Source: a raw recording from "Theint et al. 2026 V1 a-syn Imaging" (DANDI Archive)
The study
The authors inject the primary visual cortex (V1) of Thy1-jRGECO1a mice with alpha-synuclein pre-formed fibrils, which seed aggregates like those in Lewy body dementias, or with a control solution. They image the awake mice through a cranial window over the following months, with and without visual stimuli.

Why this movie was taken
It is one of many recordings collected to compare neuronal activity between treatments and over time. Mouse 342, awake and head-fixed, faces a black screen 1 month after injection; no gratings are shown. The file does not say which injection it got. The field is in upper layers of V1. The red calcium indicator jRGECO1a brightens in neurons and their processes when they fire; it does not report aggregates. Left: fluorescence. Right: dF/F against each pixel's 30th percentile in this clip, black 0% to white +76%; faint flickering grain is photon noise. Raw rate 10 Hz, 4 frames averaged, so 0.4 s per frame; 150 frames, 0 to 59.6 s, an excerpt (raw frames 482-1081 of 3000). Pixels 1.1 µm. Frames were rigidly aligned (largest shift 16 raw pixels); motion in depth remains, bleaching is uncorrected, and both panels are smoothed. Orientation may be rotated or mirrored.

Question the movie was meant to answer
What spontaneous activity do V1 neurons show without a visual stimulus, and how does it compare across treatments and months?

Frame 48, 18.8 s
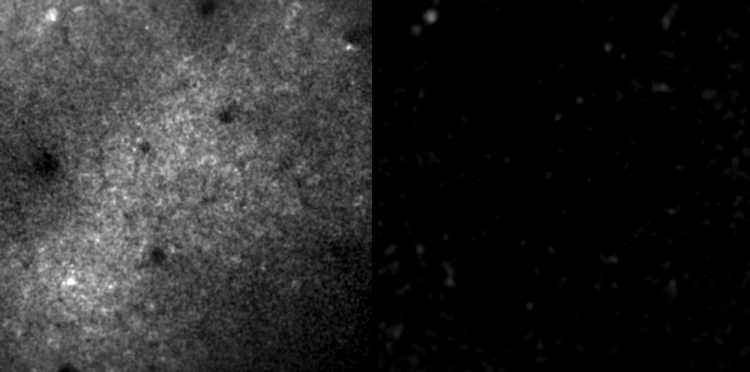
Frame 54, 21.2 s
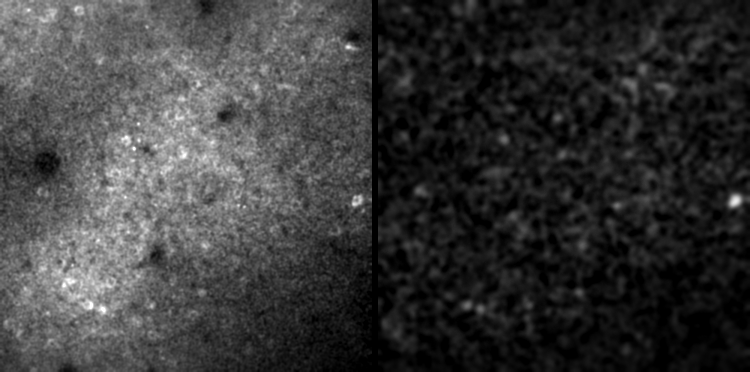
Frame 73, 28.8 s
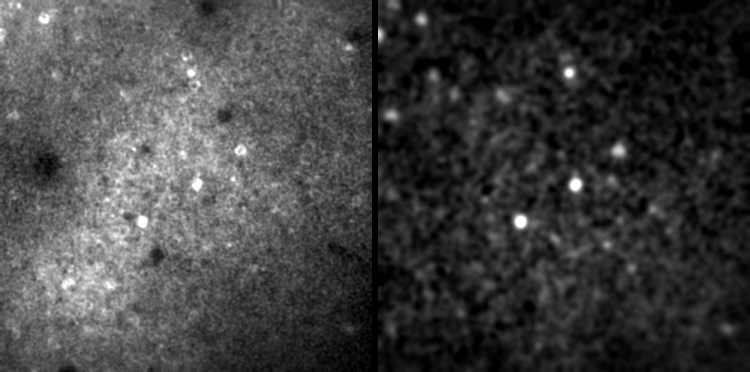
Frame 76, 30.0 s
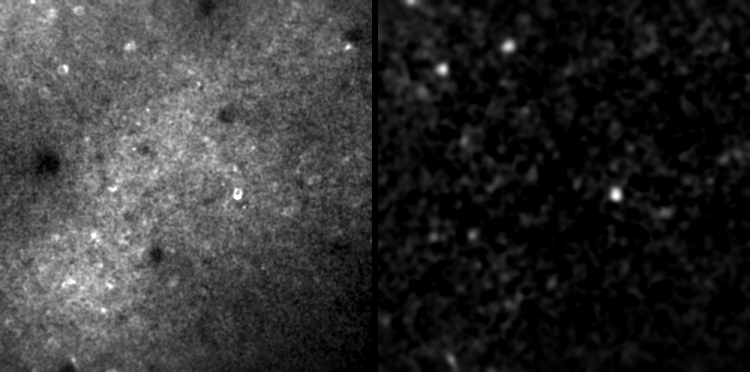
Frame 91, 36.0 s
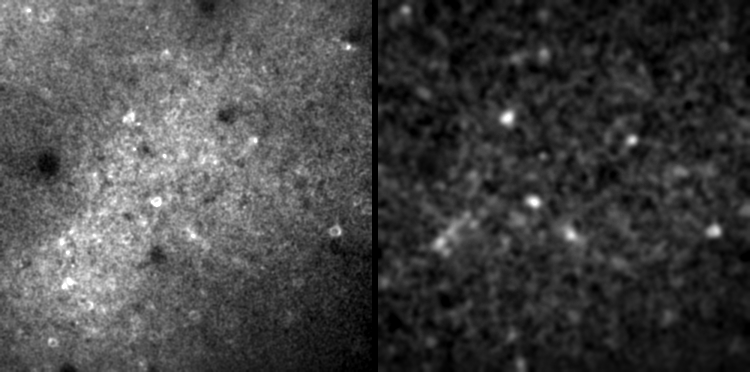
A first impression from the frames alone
Abrupt field-wide neuropil troughs, some lasting one 0.4 s frame, in a steady plane. Seen: neuropil falls 9-15% below its typical level over nearly the whole field. At 45.6 and 49.2 s it recovers within one frame. Fine points and some rings stay sharp and keep almost all their contrast, so defocus is a poor explanation, and so is a purely proportional loss of light. Inference: short lapses of shared input to labelled dendrites and axons, like the quiet phases of a synchronised awake cortex. An alternative not weighed in the notes is a change in an additive background, such as stray light or detector offset. That would also leave point contrast intact while lowering the whole field. Vessel lumens offer a test, because a stray-light or offset change lowers them by as many counts as neuropil.

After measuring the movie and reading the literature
Brief dimming of visual cortex follows quieter neurons
In all nine frames where this awake mouse's visual cortex dims most, fewer nerve cells than usual are active, so the dimming is probably mostly a real lull, but it looks like the low end of ordinary fluctuation and a small optical share cannot be excluded.

The decisive tests of cause could not be run: there are no unaveraged 10 Hz frames, laser log, behaviour, field potential or calcium-insensitive dye. What follows rests on the averaged 60 s clip and five other movies.

In awake mouse visual cortex, the haze of labelled dendrites and axons brightens and dims over the whole field. The first reader's six low points are all there, 9 to 15% below the clip median, over nearly the whole field, in an unmoved, equally sharp plane. Those at 45.6 and 49.2 s recover within one frame; 32.4 and 39.2 s are slower.

Fewer cells are active when the field is darkest: below the clip median in 9 of 9 deep frames here and 17 of 20 in other movies. The count was made after each frame was divided by its own mean, and artificial dimming does not lower it. In the grating movie the whole-field signal repeats every 4 s, the stimulus period. The indicator is fast enough for a one-frame fall.

Stray light or a detector offset is rejected: vessel lumens lose 5 to 9 counts, their surroundings 10 to 18, and noise falls with the mean. A loss of laser power is harder to exclude. Low-activity points lose 6% of contrast where the field loses 11%, and their dependence on brightness is 0.33, or 0.47 in dim frames, where pure dimming gives about 0.92. A part may therefore be optical, and in rec_16235874 points behave as pure dimming predicts, although cells fall in 6 of 6 deep frames there.

'Lapses' goes too far. Matched surrogates produce as many dips as the recording, though a modest low tail exists. For one-frame dips, cells fall below both neighbours in only 2 of 4 here and 7 of 11 overall. Active count explains 23% of brightness variance, and 7 of 22 quiet frames are of normal brightness. Mean soma traces did not follow brightness.

Could processing have made the troughs? Each movie is shown at one fixed contrast, and rigid alignment shifts pixels without changing their level. Averaging four frames could hide a brief electrical flicker or a sharper onset. The 60 s excerpt of a 300 s recording limits how typical the rate is.

Coherent neuropil sharing a component with mean cell activity is known in mouse V1 (PMC5519560). The source paper could not be opened. This is most likely ordinary biology: shared input and cortical state are inference.

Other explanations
Proportional optical loss (laser power, collection) as main cause: about 12%. For: near-proportional drop; lumens fall 8-10% against 9.5-12.7% in rings, which does not separate it because lumen light includes out-of-focus tissue; low-activity points lost 6%; in rec_16235874 their elasticity is 0.86 +/- 0.08, the same as synthetic proportional dimming (0.87 +/- 0.11), so it is not excluded there. Against: active count halves after normalisation. Elasticity of low-activity points here is 0.09 +/- 0.07 by the weighted estimate but 0.33 +/- 0.11 pooled and 0.47 +/- 0.16 in the dim half; synthetic proportional dimming gives 0.92 +/- 0.11. In troughs they lose half what the field loses; synthetic loss gives 12%. A mixture is possible. 

Additive offset or stray light: rejected, about 2%. Five lumens lose 4.7-9.0 counts, rings 10.3-17.8; noise variance falls with the mean, exponent 1.19 (0 expected). 

Detector gain: about 3%; exponent near 1, 2 expected. 

Focus or motion: about 5%; sharpness and shift are normal in troughs; blurred frames 31 and 112 are bright. 

Scan-line step: none seen, gentle row gradients only; sub-frame onsets untestable.

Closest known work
Nearest: PMC5519560 (opened, passages). Mouse V1 layer 2/3 neuropil fluctuates coherently over at least 200 um (patch correlation about 0.67 in quiet wakefulness); the shared part is also captured by mean somatic activity; it cites Kerr et al. 2005 (not opened) for spontaneous neuropil tracking the electrocorticogram. Same: field-wide coherent neuropil linked to population activity. Differs: OGB and GCaMP6s, correlations during visual stimulation, troughs not singled out. Left as new: only the count of troughs in jRGECO1a mice on a black screen, no new principle. 

PMC6338468 (opened, passages): striatal cholinergic neuropil fluctuates across the field and reflects collective firing. Differs: region, cell type, rises not falls. 

PMC6181368 (opened, passages): Thy1-jRGECO1a half-decay 110-180 ms. 

PMC8643497 (opened, passages): fibril-seeded mice, S1, raised activity and whisking-associated synchrony; neuropil only subtracted. 

PMC7758730, PMC10089924 (not opened, openings only): cortical state fluctuations in mice.

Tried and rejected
'Points keep almost all their contrast': only partly right; they lose about half as much as the field. My first elasticity, 0.09, depended on the estimator; pooled it is 0.33, and 0.47 in dim frames. Lumen proportional loss does not separate calcium from laser dimming; the absolute-count test does reject an offset. Mean soma trace was negative or flat against brightness, possibly because local contrast of silent rings falls as neuropil rises (inference); thresholded events were used instead. Separate lapses were tested with surrogates and not found; deep-frame counts are partly fixed by matching amplitudes. Row gradients slightly exceed column gradients (0.036 against 0.027), without a step. In rec_16236164 brightness has little frame-to-frame memory (0.15), so a fast non-calcium part may exist there; its synthetic check was 0.89 and real elasticity 0.47. In rec_16235974 the synthetic check gave 1.39 +/- 0.17, so elasticity is unreliable there.

